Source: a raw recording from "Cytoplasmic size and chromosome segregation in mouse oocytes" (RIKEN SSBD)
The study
The authors artificially decrease or enlarge the cytoplasm of mouse oocytes, film controls alongside, and examine how cytoplasmic size relates to the acentrosomal spindle, chromosome alignment and anaphase entry in meiosis I.

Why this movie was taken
It is one of many raw recordings made to compare oocytes of different cytoplasmic size; the file name links it to Figure 1C. Whether this oocyte was halved, doubled or a control was not recorded, nor was the stage at the first frame. Left panel: confocal fluorescence, maximum projection of 11 planes 4 µm apart. Green (EGFP) is probably spindle microtubules and magenta (mCherry) probably chromosomes; both are inferred, as the archive names no markers. Right panel: transmitted light, middle plane only. 0.119 µm per pixel, field 53 µm, so the whole oocyte may not be in view. 162 frames about 5.17 min apart, 0 to 832 min; 43 are missing and black. Smoothed, gamma 0.8, one fixed contrast per channel, so a weak channel can show mostly background; bleaching is uncorrected. Jumps of the whole field are probably the microscope re-centring. The recording was not chosen for its content and may be uneventful.

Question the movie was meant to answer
How do the spindle and chromosomes behave over time in a meiosis I oocyte, and does this depend on cytoplasmic size?

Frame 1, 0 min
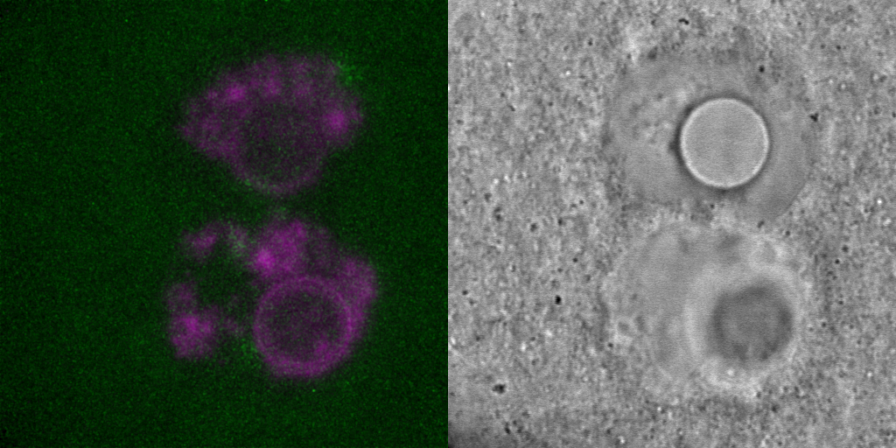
A fully grown mouse oocyte waits in prophase I with its chromosomes in a large nucleus, the germinal vesicle. When meiosis resumes, the envelope breaks down, chromosomes condense, and microtubules nucleated by many acentriolar organizing centres, and near chromatin, build a spindle without centrosomes. The spindle aligns the bivalents before anaphase I. The experiment asks how cytoplasmic volume affects this assembly and the checkpoint delaying anaphase.

Here two germinal vesicles, each about 24 µm across with a prominent nucleolus of about 10 µm, lie nearly touching in granular cytoplasm, with no plasma membrane visible between them. That points to two fused oocytes, so probably a doubled cell carrying two chromosome sets, although the cell edge lies outside the field. Both nuclei still appear intact, so the cell is at or just before meiotic resumption. The probable chromatin marker forms clumps in both nuclei and a rim around the lower nucleolus, as in the surrounded-nucleolus state of fully grown oocytes. The probable microtubule reporter is diffuse in the cytoplasm and weaker inside the nuclei; faint patches at the nuclear edges may be microtubule organizing centres. No spindle has formed.

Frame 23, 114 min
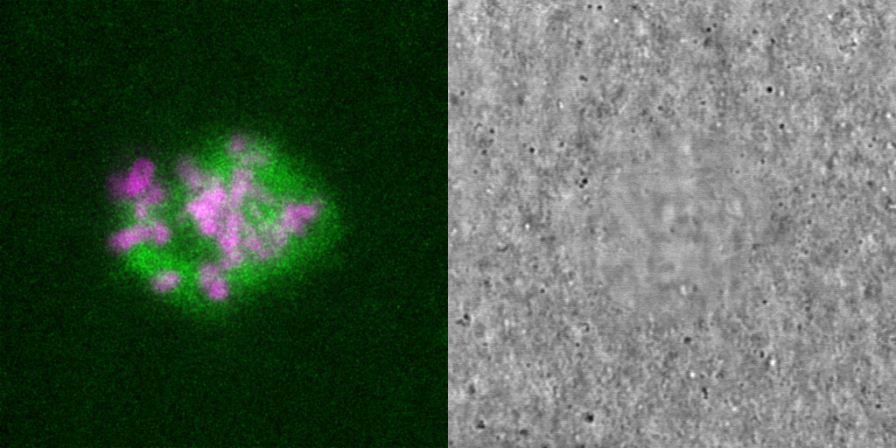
The oocyte has resumed meiosis and is now building a single microtubule mass around both chromosome sets. Over the first hour the two germinal vesicles drew together until their outlines overlapped. Their nucleoli lay at different focal heights, so the nuclei may be stacked rather than fused. Actin-based nuclear centring or microtubules could have moved them; small patches of the probable microtubule reporter, likely organizing centres, sat at their edges and junction.

The nuclear outline and nucleoli persist at 78 min but have gone by 93 min, so envelope breakdown falls between. Meanwhile the diffuse chromatin compacts into dense clumps, as expected when CDK1 activity rises. Microtubules are still sparse at 93 min but fill a region about 28 by 20 µm by 114 min. Ran-GTP near chromatin and the organizing centres probably drive this burst.

The chromosomes remain scattered, with several groups at one side, and no bipolar axis or metaphase plate has formed.

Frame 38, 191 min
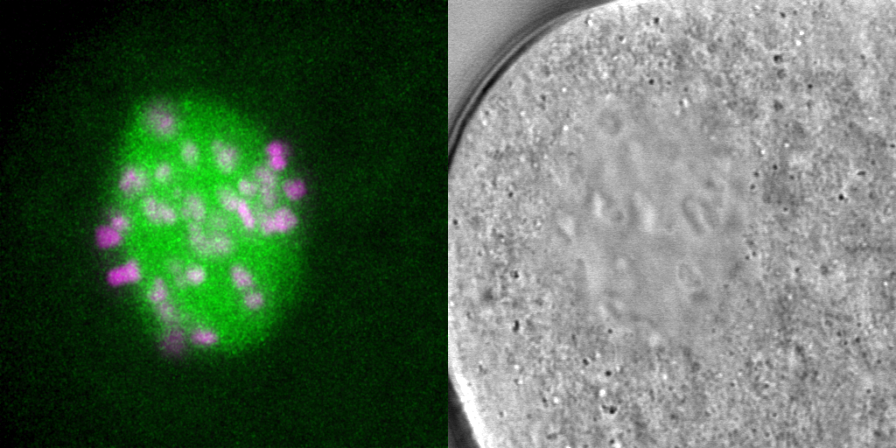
Around both chromosome sets, the oocyte enlarges its microtubules into one ellipsoidal spindle, while the chromosomes separate but do not align. By 140 min the irregular mass has become an elongated body, about 32 by 18 µm; it then broadens and turns, reaching about 31 by 22–23 µm at 191 min. This may be early bipolarization, but I see no clearly focused poles.

The chromosome clumps resolve by 140–155 min into compact bodies, probably bivalents, many at the spindle's edge. In other mouse oocytes, bivalents congress along the surface of a still-rounded spindle toward the rim of its future equator, before elongation stretches them (PMC12457643). Edge bodies would fit that stage here, although projection hides depth. Roughly 33–39 bodies can be separated between 145 and 191 min, far more than the 20 bivalents of one set and close to the 40 expected from two. They remain spread from end to end at 191 min, so this is still prometaphase.

The spindle excludes granular organelles from its interior. The cortex comes into view, and its gap to the spindle narrows, suggesting displacement toward it; cell rotation could also contribute.

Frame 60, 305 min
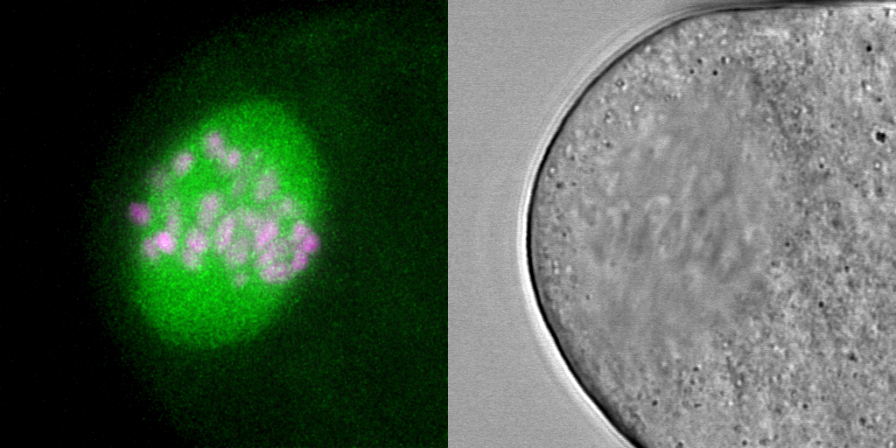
The oocyte is now organizing a bipolar spindle that draws both chromosome sets toward its middle, but alignment is incomplete, so it remains in prometaphase. The bivalents are spread through nearly the whole spindle until about 212 min. They vacate one end by 238 min and the other by 269 min, leaving two chromosome-free, still broad polar regions. Between about 227 and 284 min several bodies stretch parallel to the spindle's long axis, and matching streaks appear in transmitted light. This suggests that these bivalents are bioriented, with kinetochore fibres pulling them against cohesin-held chiasmata.

By 305 min most chromosomes occupy a loose, slanted band about 14 µm deep, with several lagging toward one pole. Delayed attachment in a large spindle with two chromosome sets could explain them, but this movie cannot separate cytoplasmic size from chromosome number.

The spindle stays about 28–31 µm long but broad, while its gap to the cortex narrows from roughly 13 to 6 µm. Actin usually drives such migration in mouse oocytes, although cell rotation or reshaping may contribute. It approaches side-on, and no homologues have separated.

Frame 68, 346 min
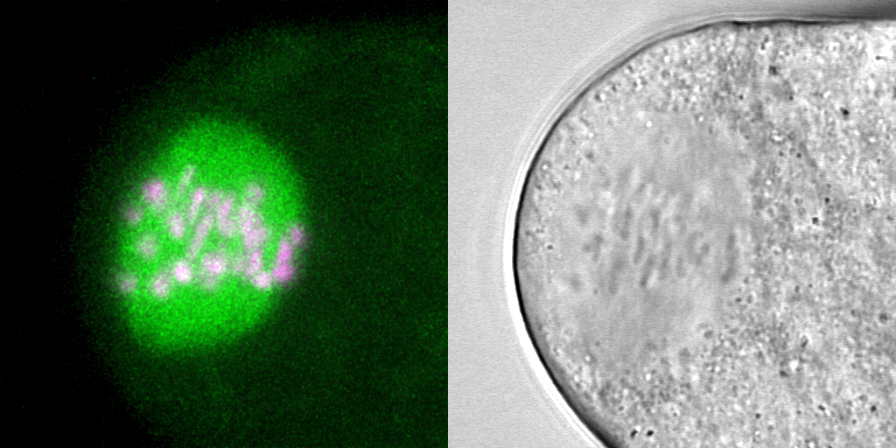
The oocyte is tightening the bivalents of both sets around the spindle equator, in late prometaphase. The stragglers on the cortical side stay displaced toward one pole until 331 min, then lie close to the main group by 346 min. Both broad polar regions are now clear of chromosomes, although the band is still roughly 14–16 µm deep, so it is not yet a tight plate.

More bivalents now form slender rods parallel to the spindle axis, some about 5–6 µm long, with sharp matching streaks in transmitted light. This strengthens the case for bioriented homologues pulled toward opposite poles while still joined at chiasmata. Rounder bodies at the band's edges could include bivalents seen end-on or not yet centred. No gap separates two chromosome groups, so anaphase I is not evident.

The spindle may be slightly shorter, at about 27 µm, and its tilt shifts, but its gap to the cortex stays near 6 µm: the earlier approach has paused, with the spindle still side-on.

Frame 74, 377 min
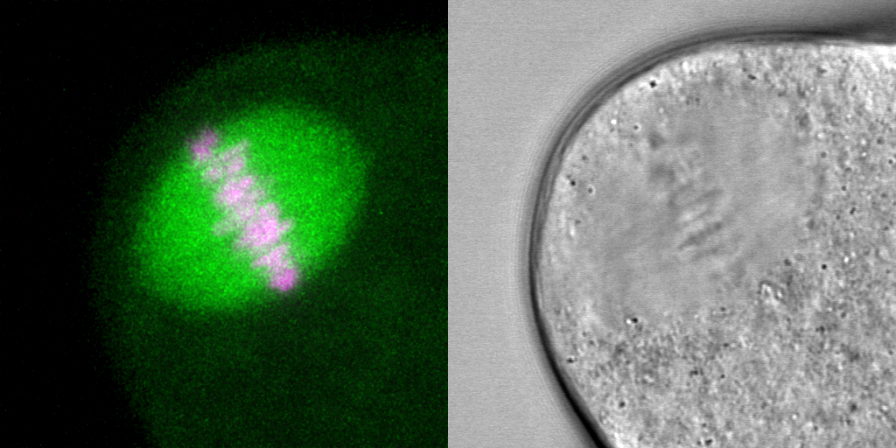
The oocyte now holds both chromosome sets in a metaphase-like plate and is turning its spindle so that one pole faces the nearby cortex. The chromosome band falls from about 14–16 µm deep at 346 min to roughly 8 µm by 357 min, then narrows more slowly to about 6 µm, spanning some 19 µm across the spindle. Balanced kinetochore pulling and polar ejection forces probably centre the bivalents. However, the spindle also swings by roughly 45°, so the abrupt early narrowing may partly reflect the plate coming edge-on; my earlier depth estimate may therefore have overstated misalignment.

Bivalents still project parallel to the spindle axis, with matching streaks in transmitted light, and no gap divides homologues, so anaphase I has not begun. Chromosomes at the plate's ends sit at the spindle margin.

The spindle remains about 28 µm long with broad poles, one roughly 6 µm from the cortex. Actin forces could turn it toward the more end-on orientation useful for polar body extrusion, but whole-cell rotation may contribute.

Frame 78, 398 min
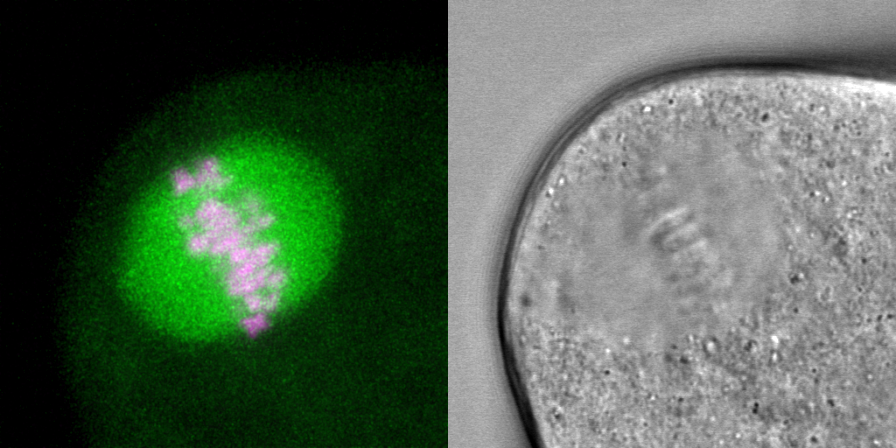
The oocyte is holding both chromosome sets near the spindle equator without starting anaphase I, and the tight plate of 377 min has loosened slightly rather than tightened further. The chromosome band deepens from about 6 µm to roughly 8 µm, as bivalents become staggered on both sides of the equator from 388 min. The spindle may be tilting again in depth, so that the projection shows the plate less edge-on. Alternatively, unequal kinetochore pulling may be shifting individual bivalents. Either way, the narrow plate at 377 min was not a stable endpoint.

Several bivalents remain stretched along the spindle axis, clearest at 393 min, so tension on joined homologues evidently persists. The gaps that open near the plate's ends separate neighbouring bivalents along the equator, not homologues moving poleward. A few chromosomes stay at the spindle margin. Continued checkpoint signalling, or simply slow APC/C activation, could explain the wait.

The spindle keeps its length near 28 µm and its gap to the cortex at about 6–7 µm, and its earlier swing has largely stopped.

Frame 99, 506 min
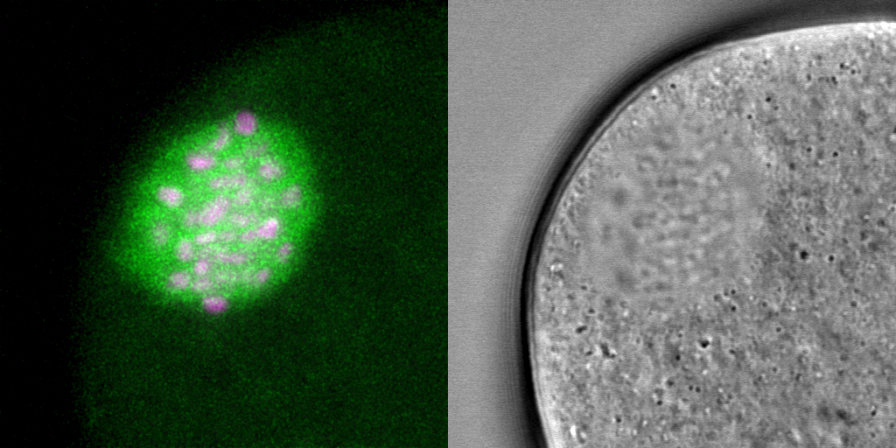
The oocyte still holds its homologues together, about seven hours after envelope breakdown, while its spindle probably tips toward the viewing axis and exposes the chromosome plate more face-on. The band broadens to about 14 µm at 414 min and narrows to about 10 µm by 434 min, without regaining the tight plate of 377 min. One bright bivalent stands clear of the band on its cortical side from 403 min; it is still displaced after the band narrows, and a similar body sits there at 506 min. If it is the same bivalent, it is a lasting candidate for an unaligned chromosome that could keep checkpoint signalling on, though its attachment cannot be judged.

From 455 min the chromosomes cover most of the spindle, and its projected length falls from about 28 to 25 µm. Foreshortening would explain both changes, favouring the earlier tilt interpretation. However, rods still lie parallel to one another, so the view is not fully end-on; true plate dispersal or spindle shortening cannot be excluded.

With less overlap, about 30 bodies are distinguishable, supporting two chromosome sets. Their scatter does not resolve into two poleward groups, so anaphase I has not begun. The spindle's gap to the cortex narrows from about 6–7 to 3–4 µm, so its paused approach has apparently resumed, probably through actin forces, although the cortex is also rounding and the tilt alters the apparent gap.

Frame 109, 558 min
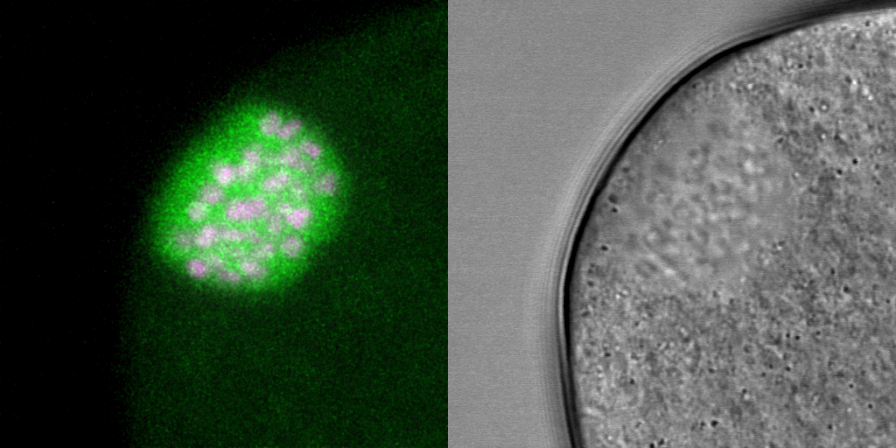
The oocyte still shows no anaphase I about eight hours after envelope breakdown, and it keeps both chromosome sets in a spindle that is probably viewed obliquely. Many bodies look rounder and shorter, especially around the margin, but the inner part of the group still contains short rods lying parallel to one another at 548–558 min. Bivalents stretched along a tilted axis would look this way, and the surviving rods argue that joined homologues remain under tension and that the view is not yet pole-on. The rods lie at roughly 35–40° to the long axis of the microtubule outline, so that long axis probably no longer marks the pole-to-pole direction. The bodies do not sort into two groups.

The two outlying bodies at opposite spindle margins at 506 min no longer stand clear of the microtubules by 558 min. They may have been drawn inward, although spindle rotation would also bring them into overlap with it. A chromosome-poor zone persists on the cortical side, probably one pole region seen obliquely.

The spindle remains roughly 24–25 µm in its longer projection and about 2–4 µm from the cortex. It is therefore holding a subcortical position, and the approach has largely levelled off. Active checkpoint signalling or slow APC/C activation remain possible reasons for the delay.

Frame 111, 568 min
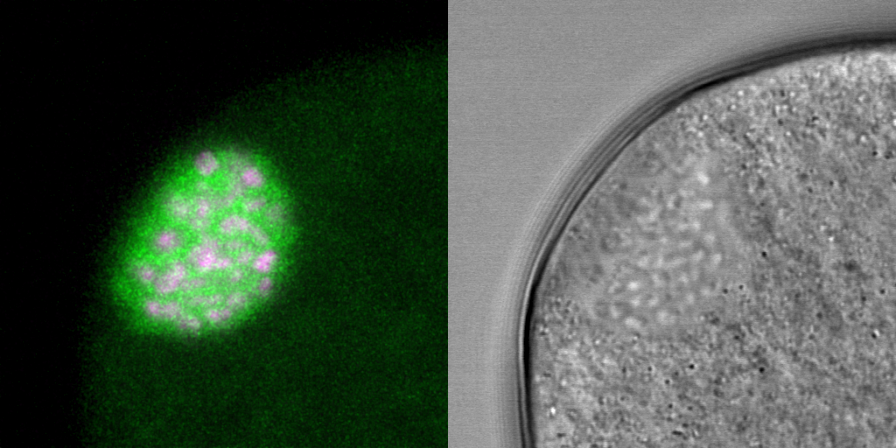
The oocyte still shows no clear anaphase I, and its bivalents largely keep their arrangement from 558 to 568 min while the whole group turns by several degrees. A few bodies change: one bright body on the cortical side dims, while another stands out at the spindle margin. The central group can still be followed, and short parallel rods remain in the inner part, so at least some homologues are still joined and stretched.

Spindle or whole-cell rotation would dim or reveal single bodies like this, especially as planes 4 µm apart sample each one unevenly. Because the spindle is probably seen obliquely, homologues starting to part along the viewing axis could be missed, but I see no two poleward groups or chromosome-free midzone, so nothing here points to anaphase onset.

The microtubules keep their broad ellipsoid, roughly 24–26 µm long and 2–4 µm from the cortex. The chromosome-poor cortical side persists and the nearby cortex shows no polar-body bulge, so the spindle continues to hold its subcortical position.

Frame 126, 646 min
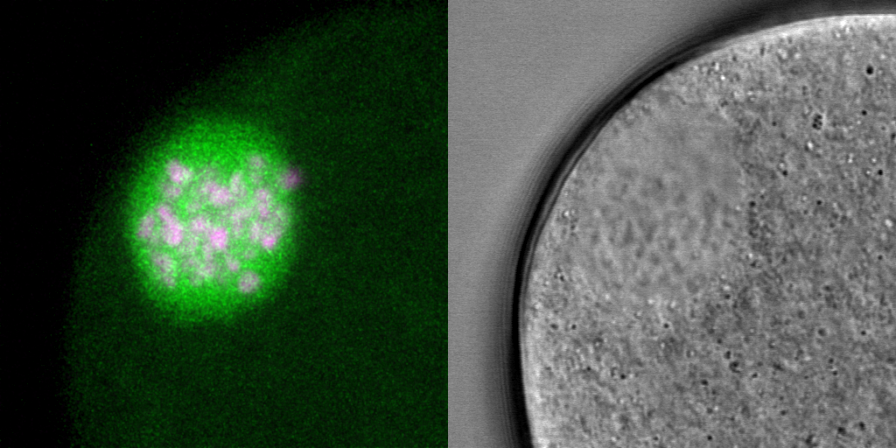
The oocyte continues to hold its bivalents in a subcortical spindle without visible anaphase I, now about nine hours after envelope breakdown. By 589 min the parallel rods have gone, and through 630 min about 30 mostly round bodies, a few of them ring-like, spread across a broad microtubule outline. A plate of bivalents from both sets would look like this with the spindle close to pole-on. By 641–646 min they gather into a broad zone about 13–15 µm deep, leaving microtubule-rich caps at opposite ends. The spindle is probably tilting partly back toward a side view, though some real regrouping is possible. Neither view divides the chromosomes into two poleward groups.

One body stands at the spindle margin facing the cell interior, dim at 610 and 630 min but clear at 620 and 646 min. It is probably a poorly incorporated bivalent sampled unevenly in depth. If its attachment is faulty, it could sustain checkpoint signalling, although the movie does not measure this. The spindle stays about 24–25 µm long and a few micrometres from the cortex, which shows no polar-body bulge.

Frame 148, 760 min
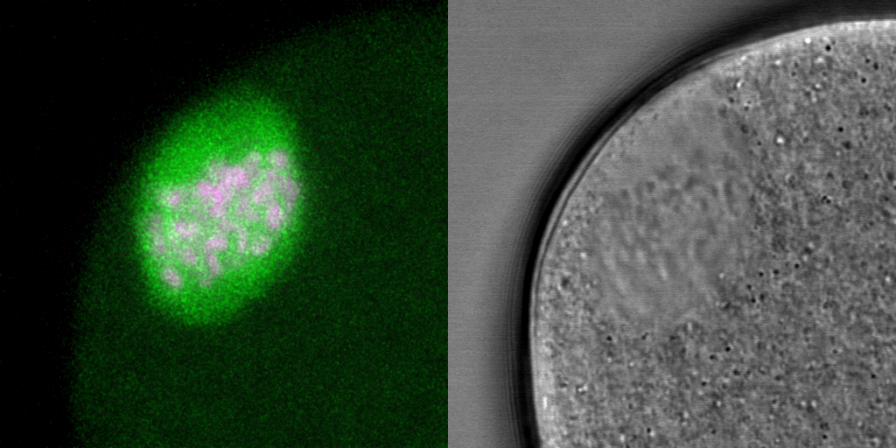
The oocyte still holds its homologues in one group about 11 hours after envelope breakdown, and its spindle has probably tilted back toward a side view. The microtubules' projected length grows from about 25 to 28–29 µm, the chromosome-free polar regions clear, and parallel streaks reappear in transmitted light. True elongation is possible, but anaphase would also be expected to separate two chromosome groups, and none appear.

The bivalents have not settled into a tight plate: their band narrows to about 12 µm by 667 min, loosens to 14–15 µm by 723 min, then returns to about 12 µm. Residual tilt may account for some of this depth. The body outside the spindle at 646 min no longer stands clear from 667 min; either it was drawn in or rotation hides it, weakening the case for a persistent outlier.

The spindle lies roughly parallel to the cortex, 2–5 µm away, with no polar-body bulge. Sustained checkpoint signalling, weak APC/C activation or imaging stress could explain such a long delay.

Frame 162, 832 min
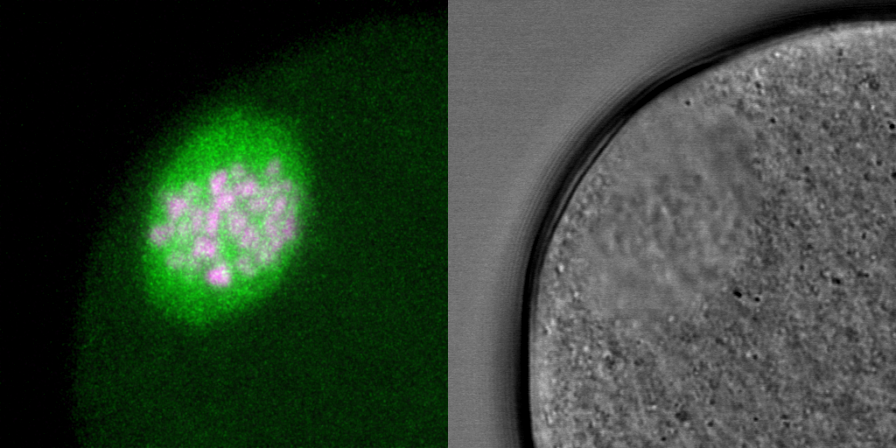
The oocyte reaches the end of the recording still in meiosis I, with its homologues in one group more than 12 hours after envelope breakdown; in other mouse oocytes anaphase I came about 7–9 h after breakdown (PMC6168559). The bivalents loosen at 785 min, form a better-defined band about 9–10 µm deep at 796 min with broad polar regions clear on both sides, then relax to about 11 µm by 801 min and stay near that depth to 832 min. Changing spindle tilt could explain part of this cycle, as could bivalents shifting around the equator under uneven kinetochore pulling. Either way, the plate does not progressively tighten.

At 832 min one bright body sits at the polar edge of the band. It may be an off-centre bivalent, or several overlapping in projection, but its attachment cannot be judged.

The spindle stays about 26–29 µm long and 3–5 µm from the smooth cortex, with no polar-body bulge. The oocyte has therefore assembled and moved its spindle without completing division; checkpoint signalling, weak APC/C activation and imaging stress remain indistinguishable. This single movie cannot attribute the delay to cytoplasmic size rather than doubled chromosomes.

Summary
A mouse oocyte builds its meiosis I spindle without centrosomes: microtubules nucleate near chromatin and at organizing centres, then sort into two poles that pull on paired homologues. This cell, probably two fused oocytes, began with two germinal vesicles, which drew together before their envelopes broke down between 78 and 93 min. By 114 min one microtubule mass surrounded both chromosome sets, and by 191 min it was an ellipsoid with some 33–39 separable bodies scattered through it, close to the 40 bivalents of two sets. Chromosome-free polar regions opened by 269 min, and bivalents stretched along the axis, suggesting biorientation. They gathered into a narrow plate at 357–377 min, which loosened slightly by 398 min and clearly by 414 min. Meanwhile the spindle approached the cortex, probably through actin forces, and then stayed within a few micrometres of it. From about 455 min it probably tipped toward pole-on, most so at about 590–630 min, and by 760 min it had tilted back. No homologue separation or polar body was visible by 832 min, more than 12 hours after envelope breakdown.

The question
The movie answers the behavioural half partly and the size half not at all. It shows one spindle forming (114–191 min), becoming bipolar (by 269 min), congressing most bivalents (305–377 min) and then holding them without visible anaphase. The looser chromosome group from 403 min and at 832 min suggests that alignment was not stably maintained, but spindle tilt, projection and 4 µm plane spacing could also produce it. The two nuclei at 0 min suggest doubled cytoplasm together with doubled chromosomes, so their effects cannot be separated. Three one-nucleus oocytes filmed in the same dataset separated their homologues about 7–8 h after envelope breakdown, so this oocyte's delay stands out and a separation would probably have been visible. Their cytoplasmic sizes were not recorded, so they are not matched controls; checkpoint activity, fusion damage and imaging stress remain open causes.

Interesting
1. Two chromosome sets shared one spindle (114–191 min). The neighbouring nuclei may have released chromatin signals and organizing centres into one assembly zone. A single spindle is fairly certain within this field; the mechanism is a guess. Fusing oocytes with nuclei held apart, with Ran-GTP or organizing centres perturbed, would test whether distance decides.

2. The spindle came within about 6 µm of the cortex by 305 min, yet anaphase did not visibly follow. Mouse spindles normally reach the cortex before anaphase (PMC6168559), so arrival there is evidently not enough to trigger it. The proximity is clear; active migration is moderately sure, because rotation or reshaping could contribute. Imaging securin or cyclin B1 and Mad2, inhibiting Mps1, and disrupting actin would separate these controls.

3. The plate narrowed by 377 min, then loosened, with one bivalent displaced toward the cortical pole from 403 min and repeated spreading to 832 min. Kinetochore attachments may be unstable in this broad spindle; in other mouse oocytes, spindles that elongate poorly leave outer bivalents unstretched and delay anaphase (PMC12457643). Confidence is low because the spindle tilts. Finer three-dimensional imaging with kinetochore and pole markers, plus a cold-stable microtubule assay, would distinguish real movement from changing view.

